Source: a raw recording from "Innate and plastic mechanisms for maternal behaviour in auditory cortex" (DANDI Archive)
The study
Isolated mouse pups emit ultrasonic distress calls. The authors imaged calcium in excitatory or inhibitory neurons of the auditory cortex of female mice during pure tones, recorded pup calls and calls morphed to be faster or slower, to ask how much sensitivity to pup calls is innate and how experience and oxytocin shape it.

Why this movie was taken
It is one of many recordings made to measure how neurons respond to different inter-syllable intervals. The animal is a pup-experienced virgin female (C57BL/6), co-housed with a mother and litter; left auditory cortex, in vivo two-photon imaging. The calcium indicator (type not recorded) is in inhibitory neurons; brighter means more calcium, which rises with firing. Tempo-morphed pup calls were played, but sound times are not stored; the session label suggests morphs of calls 61f and 71b (our reading). One grey panel, 230 frames about 0.26 s apart, 0 to 58.62 s, cut from raw frames 11-244 of 820. A 5-frame (1.3 s) running mean and slight smoothing blur fast changes; contrast is fixed, with no motion or bleaching correction. Flickering grain is photon noise. Scale and orientation unknown. The clip was not chosen for its content and may be uneventful.

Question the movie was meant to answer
Do inhibitory neurons change brightness while tempo-morphed pup calls are played, and if so which cells, when and how strongly?

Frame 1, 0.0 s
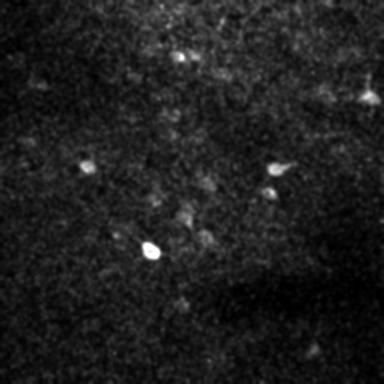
Sparse inhibitory neurons of the left auditory cortex carry the calcium indicator here, while the excitatory majority around them is unlabelled and dark. In mouse cortex, interneurons are a minority of neurons. They receive thalamic and local excitatory input and release GABA, which sets the gain and timing of their neighbours' responses. Spikes open voltage-gated calcium channels, so firing brightens the soma within a fraction of a second, and calcium clearance dims it more slowly. Pup calls are trains of syllables, and the experiment asks whether these cells follow particular inter-syllable intervals in a female experienced with pups.

About half a dozen somata stand out. One is by far the brightest, one extends a tapering process, probably a proximal dendrite, and the dimmer cell beside it has a darker centre, as expected if the indicator is kept out of the nucleus. A cell near the edge of the field also sends out a thin process. Fainter, blurred cells probably lie partly out of focus, and the diffuse haze is probably neuropil. The large dark zone may be shadowed by a vessel above.

A single frame cannot separate high calcium from strong indicator expression, so even the brightest cell is only a baseline against which later changes can be judged.

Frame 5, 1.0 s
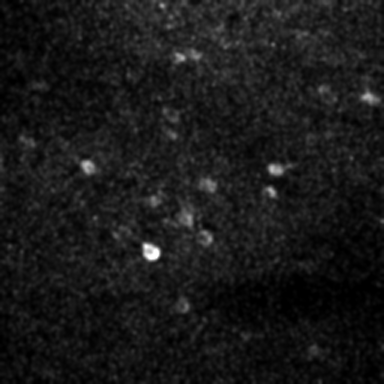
Several interneurons and the neuropil are losing calcium in step, as though activity from just before the clip is being cleared by extrusion and buffering. Over 1 s the left cell of the upper pair falls by nearly 40%, the dendrite-bearing and edge somata by about a third, the small cell below the dendrite-bearing one by a fifth, and the haze by a similar amount. The cells of the central cluster hardly dim, so neither bleaching nor a drop in excitation light explains it.

The plane is probably unchanged. The pattern of dark, unlabelled bodies within the haze keeps its layout, whereas a shift in depth would redraw it. The faint somata that seem to sharpen into rings are dim enough for photon noise to reshape them. The brightest cell gains a dark centre because its cytoplasm falls below the display ceiling; that ring fits indicator kept out of its nucleus.

What drove the earlier activity is unknown. The clip opens about 3 s into the recording, so an early sound or the start of scanning are guesses only.

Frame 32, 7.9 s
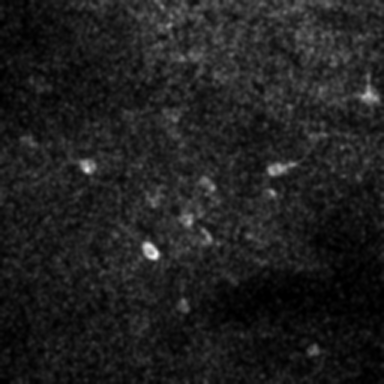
The lower cell of the central cluster, the one beside the brightest cell, fires a brief burst of its own. Its soma nearly doubles in brightness by 4.1 s and is back to baseline by 5.1 s, while the middle and upper cells next to it stay flat. A rise confined to one soma, with the plane steady, is hard to explain except by calcium entering that cell.

The tissue then moves. From about 4.9 to 7 s the field slides by a little under a tenth of a soma width, and the fine pattern of the haze no longer fully matches. Over the same seconds the brightest, dendrite-bearing, left-hand and middle cluster somata dim together by about half or more, lowest near 5.9 s, and the faint cell at the tip of the dark zone almost vanishes. The upper and lower cluster cells hold their brightness, as expected if a small shift in depth or tilt takes some somata off their centres and spares others. Falling calcium could add to it.

By 7.9 s most somata have recovered and the neuropil is brightening, most in the tissue above the upper pair. This is probably a new calcium rise, since it exceeds the level before the dip.

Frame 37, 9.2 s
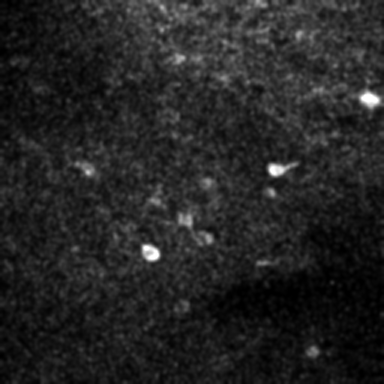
Several interneurons and the neuropil gain calcium together. In 1.3 s the dendrite-bearing soma brightens by about 80% with its outline and dendrite preserved, the edge soma doubles by 9.0 s, the left cell of the upper pair more than doubles, the lone cell beyond the dark zone gains half again, and the haze rises by up to a quarter. A short neurite near the dark zone flashes on as well, probably a dendrite or axon carrying its own calcium rise.

The field slides sideways by less than a tenth of a soma width, but the fine pattern of the haze stays in register, so a change of plane is unlikely to be the main cause. The left-hand cell goes the other way, dimming from 8.2 s, so brighter illumination is not the cause either.

The edge cell's upright process does not brighten with its soma. Calcium may have risen mainly in the soma, or the process may belong to another cell crossing it; a small local tilt cannot be excluded. These rises look like firing, but without sound times they cannot be called responses to a call.

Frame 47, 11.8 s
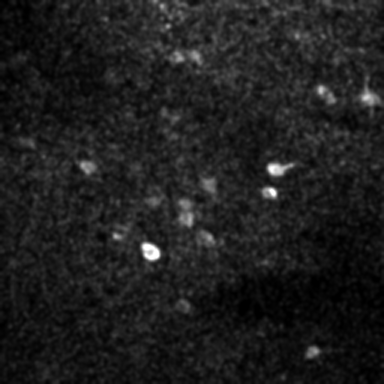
Different interneurons reach their calcium peaks one after another rather than all at once. The edge soma halves by 10.5 s as the middle cell of the central cluster peaks near 10.2 s. Then the small cell below the dendrite-bearing one climbs about two and a half times, the cell next to the edge cell roughly triples between 10.5 and 11.5 s, and the right cell of the upper pair doubles. The short neurite near the dark zone fades over the same seconds, and the haze begins to fall after about 11 s. Rises this large, in neighbours that peak at different times, fit separate bursts of firing.

The tissue moves briefly near 10.0 to 10.5 s, when the fine pattern of the haze mismatches. The dendrite-bearing, brightest and left-hand somata dip then and recover, so that shared dip is probably motion. The later rises come after the pattern is back in register, which makes refocusing a poor explanation for them.

The left-hand cell remains below its level at 8.2 s while its neighbours brighten, so the interneurons are not a single synchronous group here.

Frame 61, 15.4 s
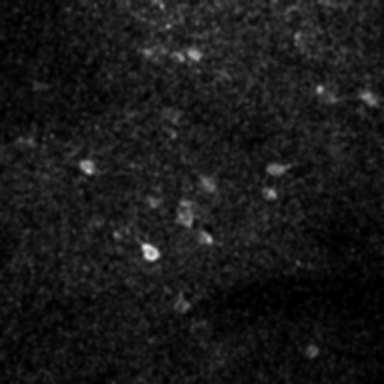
The dendrite-bearing interneuron and the small cell below it lose calcium after a period of higher firing. The dendrite-bearing soma falls by about 60% over 3.5 s with much the same outline, and the small cell peaks at 12.3 s and then falls by the same proportion. The lone cell beyond the dark zone and the cell next to the edge cell decline as well. Falls spread over seconds fit calcium extrusion and buffering, and the fine pattern of the haze stays in register, so a loss of focus is unlikely to be the main cause.

Other cells rise meanwhile. The right cell of the upper pair brightens by more than half to a peak near 14 s, and the left-hand cell ends slightly brighter, so bleaching is not responsible for the fall.

The edge soma brightens again by about half at 12.3 s, stays high until 13.1 s and then drops quickly. Its upright process is dimmer during this rise than just before it, which again suggests calcium confined mostly to the soma. By 15.4 s soma and process are both faint. No change can be tied to a call.

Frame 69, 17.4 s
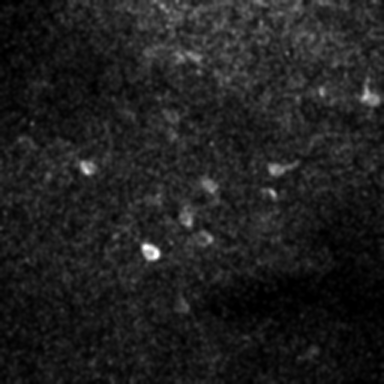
The neuropil and some interneurons begin a new calcium rise while others are still losing calcium from the last one. From about 16 s the haze brightens by up to 40%, most in the tissue above the upper pair. The edge soma brightens by about two thirds over its lowest level, its upright process becomes visible again with it, and the brightest cell gains a third. A faint, wavy neurite emerges below the edge cell, probably one of the fine processes that make up the haze.

The right cell of the upper pair and the lone cell beyond the dark zone keep fading, as expected of slow calcium clearance after their earlier peaks. Because cells move in opposite directions while the fine pattern of the haze stays in register, neither brighter illumination nor a new depth is the simplest cause.

The dendrite-bearing soma stays low, gaining only modestly. The small cell's crescent and the ring in the lower cluster cell are within what photon noise does to dim somata, so they do not show a change in firing or in focus. No call response can be assigned.

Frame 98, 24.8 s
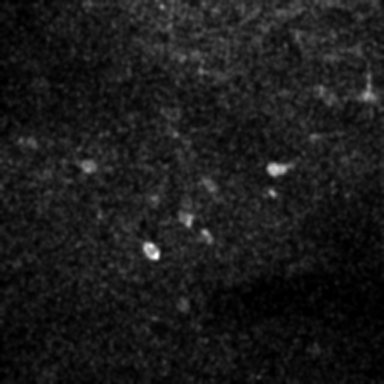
The dendrite-bearing interneuron moves into a sustained state of raised calcium while the surrounding neuropil pulses. Its soma brightens by about 70% between 17.4 and 18.7 s and stays high to 24.8 s, peaking near 22.5 s. The haze rises and falls three times, near 18.2, 20.2 and 22.4 s. The fine pattern of the haze stays in register, so focus is an unlikely cause. A soma that holds its level through pulses about 2 s apart suggests repeated firing, with each rise added before the last has been cleared.

The edge cell behaves differently. Its soma doubles between 19.2 and 20.7 s, stays high to about 21.5 s and then falls by half, while its upright process is faint at the peak and clear again afterwards. A short burst in the soma is plausible, though a small local shift could also favour soma over process.

The left-hand cell and the right cell of the upper pair lose brightness over the interval, and the lone cell beyond the dark zone is almost invisible by 20 s. The activity is therefore selective, and the three neuropil pulses cannot be matched to sounds.

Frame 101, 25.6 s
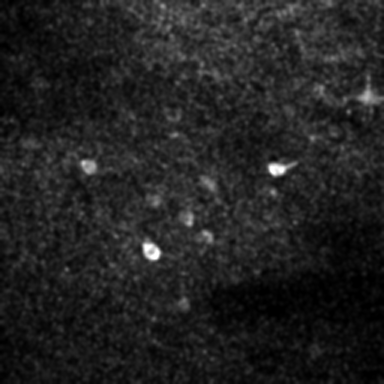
A shared calcium rise begins across interneurons and neuropil. In 0.8 s the left-hand soma brightens by about 60%, the faint cell left of the central cluster by half, the edge and dendrite-bearing somata by about 40% and the brightest soma by a third. The haze rises by about 30% everywhere, including tissue far from any labelled soma. Haze here should come from the labelled cells' own fine processes, so it acts as a readout of the whole inhibitory population, as shown for cholinergic interneuron neuropil in striatum (PMC6338468).

This is better explained by firing than by focus or light. The small cell below the dendrite-bearing one and the right cell of the upper pair dim at the same moment, which brighter illumination would not allow, and the fine pattern of the haze stays in register. The dendrite-bearing cell's process stands out more as its soma brightens, as calcium in a dendrite would produce.

The real onset may be faster than the gradual climb seen, because the running mean spreads it. A common drive such as a sound, arousal or movement is likely, but the movie does not say which.

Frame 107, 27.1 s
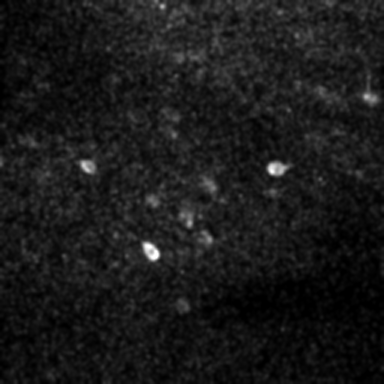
The shared calcium rise peaks and is cleared within about a second. The brightest, edge, left-hand and dendrite-bearing somata all peak between 26.1 and 26.4 s, the last at 1.6 times its brightness of 24.8 s and as bright as the normally dominant cell. The haze peaks at 26.1 s across the field and is nearly back to its earlier level by 27.1 s. Somata fall more slowly than the haze, as expected if thin processes, with more surface for their volume, clear calcium faster.

The close timing over widely separated cells points to a common drive. The pattern of the haze stays in register, so the plane has not visibly moved. The lower cluster cell barely takes part and the small cell below the dendrite-bearing one stays dim, so the drive reaches only some interneurons.

Sound is one candidate. Movement is another: in mouse auditory cortex, VIP interneurons are activated when the animal moves (PMC6751373). Nothing in this recording separates the two.

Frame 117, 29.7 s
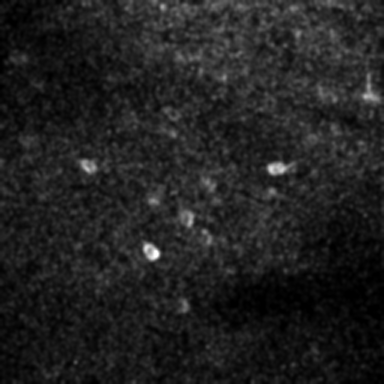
A second, weaker shared calcium rise follows the first. The haze reaches its low point near 27.5 s and then climbs, and at 28.9 s the left-hand and brightest somata and the faint cell at the tip of the dark zone reach small peaks together. The left-hand cell gains nearly half over its level of a second earlier, the brightest about a tenth. After that these three decline, while the haze above the upper pair goes on rising to 29.7 s.

The dendrite-bearing soma is out of phase. It keeps losing calcium until 28.2 s, by then a third below its level at 27.1 s, and only afterwards brightens again, by about a quarter. It may be recovering from its much larger burst, or be driven by a different input.

The edge cell stays low, and changes in its process and in the small cell's crescent are no larger than photon noise makes in faint structures. The fine pattern of the haze remains in register, so this is probably neuropil and somatic activity rather than an excursion in depth. No sound can be assigned.

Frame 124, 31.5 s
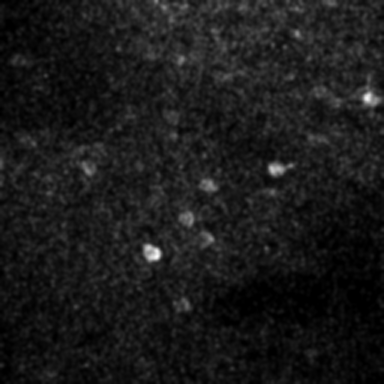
Calcium peaks in several interneurons and the neuropil, then falls sharply while the tissue probably shifts a little. The dendrite-bearing and left-hand somata peak at 30.2 s, the edge and brightest cells about 0.8 s later, and the haze at 30.7 s. By 31.5 s the haze has lost nearly a third of its brightness, the dendrite-bearing soma a third, the left-hand soma 60% and the faint cell left of the central cluster about 70%.

Clearance after shared firing would produce this direction of change. The speed and depth of the last two falls are less typical, and from about 30.5 to 31.5 s the fine pattern of the haze matches its usual layout slightly less well, so a small displacement probably exaggerates the loss. The dark streak below the edge cell is too noisy to decide between the two.

The edge cell's rise by about 70% is more secure: its process brightens with the soma at 30.7 s, as calcium spreading along a dendrite would appear. No call response can be assigned.

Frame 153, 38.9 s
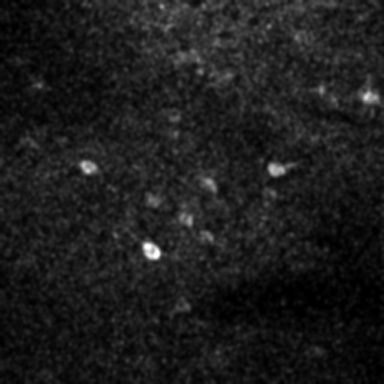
The left-hand, brightest and edge interneurons each go through a slow rise in calcium while the neuropil stays nearly flat. The left-hand soma triples from its lowest level to a peak at 36.3 s. The brightest climbs by about 70% to a peak at 37.1 s, and the edge soma, low until about 34.8 s, more than doubles to a peak at 37.4 s. The staggered peaks suggest separate firing with partly shared drive rather than one burst.

The dendrite-bearing soma shows no comparable rise and dips to its lowest near 37.9 s. The haze changes little through the main climb, and its fine pattern stays in register, so neither brighter illumination nor a new depth is a good explanation.

After the peaks the three somata lose calcium over about 1 to 2 s, and the left-hand cell ends well above where it began. The brightest cell's dark centre seems to fill at the peak because its signal reaches the display ceiling, so that change does not indicate refocusing. None of the rises can be tied to a call.

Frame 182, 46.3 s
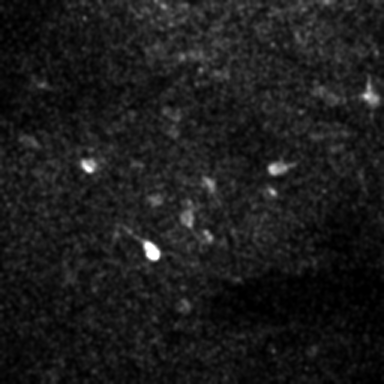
The brightest interneuron switches to a high-calcium state, with a slower rise in several neighbours. Until about 44 s activity is low: the brightest and left-hand somata fade, and the dendrite-bearing soma, after a modest high near 41 s, falls by 40% to 43.5 s. The brightest soma then jumps by about 40% between 44.0 and 45.1 s and holds a plateau to 46.3 s, consistent with a lasting increase in firing. A long, thin process comes into view at its tapered end, probably a dendrite filling with calcium.

The left-hand soma nearly doubles from 43.0 to 46.3 s and the dendrite-bearing soma gains about 60% from 43.5 s, so all three share the rise, though with different speeds. The edge cell also brightens, reaching its peak at 44.5 s.

The fine pattern of the haze stays in register, which argues against refocusing. The brightest cell's dark centre disappears because its signal has reached the display ceiling, so its peak size is underestimated. The haze rises only a little, so this looks like firing in a few cells rather than a field-wide event. No sound can be assigned.

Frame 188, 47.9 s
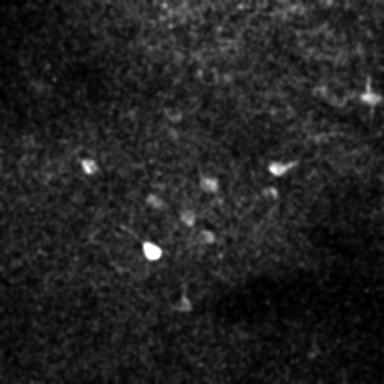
A shared calcium rise develops across interneurons and neuropil, on top of the brightest cell's plateau. From about 46.8 to 47.9 s the dendrite-bearing soma gains about 30% and its dendrite stands out more, the upper cell of the central cluster and the cell left of it gain 30 to 40%, and the faint cell at the tip of the dark zone brightens by more than half. The haze rises by about a quarter to a third in all parts of the field, as expected if many labelled processes take in calcium at once.

The tip cell now shows a clear body with an upright process, which a higher signal would make visible; it lies well away from the neurite that flashed near the dark zone at 9.2 s.

The left-hand cell dips until 47.4 s and then starts to recover, and the middle and small cells take no clear part, so illumination did not simply increase. The fine pattern of the haze stays in register, among the best matches in the clip, so a sliding plane is not needed. A common drive is likely, but its source is unseen.

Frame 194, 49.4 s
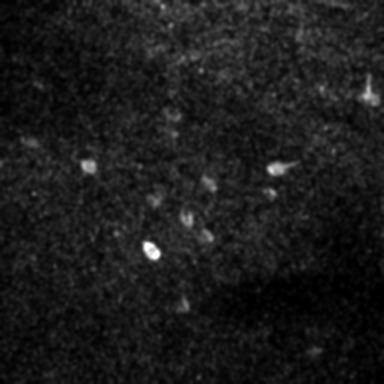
The shared calcium rise peaks and is cleared. The haze, the brightest and the dendrite-bearing somata peak at 48.1 s, with the faint cell left of the central cluster, and the left-hand soma about half a second later. By 49.4 s the dendrite-bearing and brightest somata have lost about a fifth, the left-hand soma 30%, the upper cluster cell over a third, and the haze about a quarter. The closely timed fall over about a second fits calcium extrusion after a brief common burst.

At the peak about half of the distinct somata stand well above their usual level, which makes this one of the clearest shared events so far. The middle cluster cell changes little, so participation is selective.

The brightest cell's dark centre reopens because its signal drops below the display ceiling. Its thin process fades at the same time, as expected if its dendrite loses calcium too. The rings and slivers in the dim cluster cells are within photon noise, and the haze keeps its fine pattern, so a change of depth is not required. No call response can be assigned.

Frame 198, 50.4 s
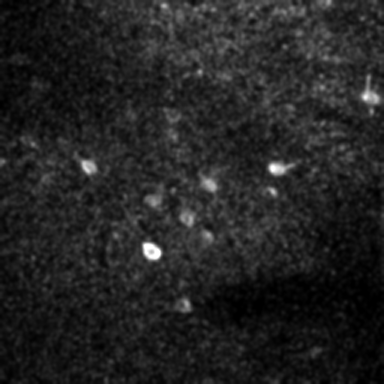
Another shared calcium rise begins abruptly after a quiet second. Until 50.2 s most somata and the haze are at or near the level left by the last event. In the final 0.3 s the upper cell of the central cluster brightens by nearly half, the dendrite-bearing soma by more than a quarter, the left-hand soma, the faint cell left of the cluster and the cell at the tip of the dark zone by about a fifth to a quarter, and the haze by about a quarter. Because the running mean spreads each change over 1.3 s, the true onset is probably sharper and slightly later than it appears.

So many cells rising within one or two frames points to a common input reaching the local interneurons. The lower cluster cell does not follow, and the fine pattern of the haze stays in register, so neither illumination nor a change of depth explains it.

This comes about 2 s after the last such peak and involves largely the same cells, which suggests a recurring drive. Sound, arousal and movement all remain possible.

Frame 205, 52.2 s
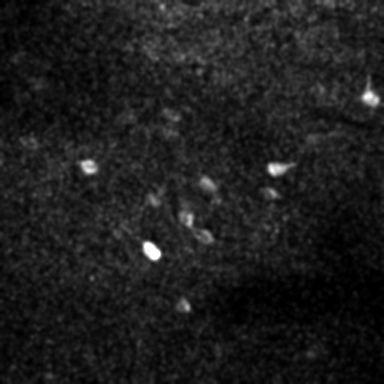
The shared calcium rise reaches its peak across much of the visible inhibitory population. At 51.2 to 51.5 s the tip cell and the one left of the central cluster stand at about twice their level at 50.2 s, the upper cluster cell at 1.8 times, the left-hand and dendrite-bearing somata at about 1.7 times, and the middle cluster cell, rarely involved before, at 1.5 times. The haze is up by half. The brightest cell sits at the display ceiling, so its true rise is hidden.

A peak shared within about 0.3 s by cells far apart, while the fine pattern of the haze stays in register, is strong evidence for synchronous activity. It is also not illumination, because the small cell below the dendrite-bearing one and the upper pair do not rise.

From about 51.7 s the haze and most somata fall, as calcium is extruded and buffered. The edge cell is later, peaking at 52.2 s, so its drive or its clearance differs. Tempo-morphed calls could evoke such a burst, but so could movement or arousal, and no sound can be assigned.

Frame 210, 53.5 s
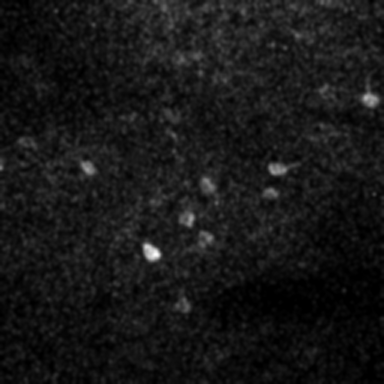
The participating interneurons clear their calcium together after the shared burst. Over 1.3 s the left-hand soma halves, the dendrite-bearing soma falls by nearly half, the edge and tip cells by about 40%, the brightest by almost 30%, and the faint cell left of the central cluster nearly disappears. The haze returns to one of its lowest levels in the clip. Closely timed decay over about a second fits extrusion and buffering after synchronous firing.

The edge cell holds its brightness until about 53.2 s and then drops, consistent with its later peak. The middle and lower cluster cells lose less, so the fall is not a simple dimming of the light.

The fine pattern of the haze stays in register, so a new depth is not needed. As the somata dim, photon noise makes their outlines look smaller and uneven, and the dark streak below the edge cell loses contrast against a dimmer haze. The event cannot be assigned to a call.

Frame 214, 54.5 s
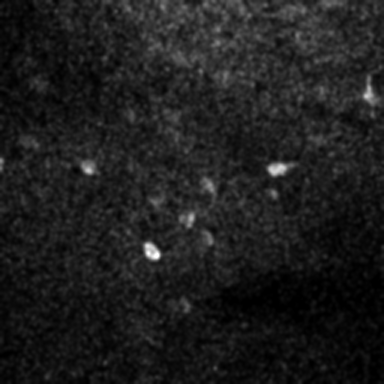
The dendrite-bearing interneuron and the neuropil gain calcium again after a short quiet period. The soma brightens by about 70% in 1 s with a similar outline, and the haze rises by a quarter over most of the field and by half in the tissue above the upper pair. The left-hand soma and the faint cell left of the central cluster begin to follow from about 54.3 s.

The rise is more restricted than the one near 51 s. The brightest cell hardly changes, and the small, tip and lower cluster cells fade a little. The edge soma brightens only briefly, then falls back, and its narrower look at 54.5 s goes with this dimming.

The fine pattern of the haze stays in register, so firing is a better explanation than a swing in depth. The dendrite-bearing cell is again the soma that follows the neuropil most closely, as near 26 and 51 s. It may share its input with the population whose processes form the haze. No call response can be assigned.

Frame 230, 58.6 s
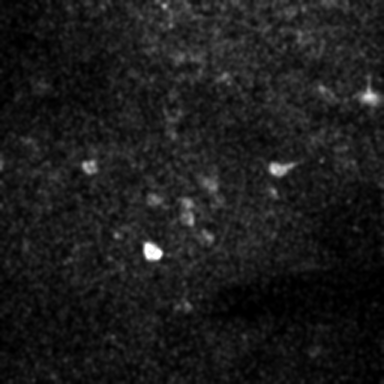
The shared activity settles and the interneurons go separate ways, ending with a new rise in the brightest and edge cells. The haze and the dendrite-bearing soma peak near 54.8 s and the brightest cell near 55.3 s. The haze then falls by a third to a low at 57.1 s and the dendrite-bearing soma to a low near 57.3 s, as after earlier shared rises. The left-hand soma does not follow: it stays high from 55.8 to about 57.3 s and then fades, so its firing is probably prolonged.

From 57.3 s the brightest soma climbs by about a quarter to 58.6 s, and the edge soma doubles from its low at 57.1 s. The dendrite-bearing soma recovers partly, and the haze rises slightly.

The field drifts sideways by about a tenth of a soma width near 57 s, but its fine pattern stays in register, so the plane has not visibly changed. The shifting shapes of the dim cluster cells are within photon noise.

Across the clip, interneurons clearly change calcium, singly and together, but missing sound times leave no secure call response.

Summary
Inhibitory interneurons in auditory cortex receive thalamic and local excitation and release GABA, which shapes the gain and timing of their neighbours' responses. Firing lets calcium into the soma and brightens the indicator; clearance then dims it.

Here, most brightness changes probably report calcium. The fine pattern of the neuropil stayed in register, apart from about 4.9 to 7 s, a moment near 10 s and, weakly, 30.5 to 31.5 s, when the tissue moved and several somata dimmed together. Some cells rose on their own: the lower cluster cell nearly doubled at 4.1 s, and the small cell below the dendrite-bearing one and the cell next to the edge cell climbed two- to three-fold near 12 s. The dendrite-bearing cell was high near 9 to 12 s, low by 15.4 s and raised again from 18.7 s. Shared rises with the neuropil followed, clearest near 26, 48 and 51 s, each cleared over one to two seconds. The left-hand, brightest and edge cells peaked in turn between 36.3 and 37.4 s. The brightest cell stayed high from 45 to 52 s, fell, and was high again at 58.6 s, so bleaching did not steadily dim it.

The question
The movie answers this in part. Inhibitory neurons do change brightness during the recording, and several do so together. Near 51.3 s, 8 of 14 measured somata stood more than 30% above their own median level, with the dendrite-bearing and left-hand cells at about 1.7 times and two faint cells at about twice their level a second earlier. Near 26 s the dendrite-bearing, left-hand, brightest and edge cells peaked within 0.3 s of each other.

Without sound times none of this can be assigned to a call or an inter-syllable interval. Movement or arousal could drive the same bursts. Small shifts in depth are not excluded, and the brightest cell reaches the display ceiling, so true response strength is not measured.

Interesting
First, the neuropil and a recurring set of interneurons rose together, near 26, 48 and 51 s. The dendrite-bearing soma followed the haze most closely over the clip (correlation 0.74). In this labelling the haze should be the interneurons' own processes; in striatum such neuropil reports collective interneuron firing (PMC6338468). Confidence that the activity is shared is fairly high; its cause is unknown. Sound triggers, with face and body video, would separate hearing from movement, which activates VIP cells in auditory cortex (PMC6751373).

Second, other interneurons ignored these events. The small cell, the lower cluster cell, the upper pair and the cell next to the edge cell showed little or no correlation with the haze (below 0.2) yet most had large rises of their own. In visual cortex, spontaneous activity is more correlated within an inhibitory subtype than between subtypes (PMC9279161), so the two groups may be different subtypes. Confidence is moderate for the split and low for the cause. Staining the same cells for parvalbumin, somatostatin and VIP would test it.

Third, the edge soma doubled near 9.0 s and again near 20.7 s without its upright process brightening, whereas near 30.7 s both rose. Calcium may sometimes stay in the soma and sometimes spread along the dendrite, or the process may belong to another cell. Confidence is low from a single plane. A volume stack and a calcium-insensitive red label would decide.

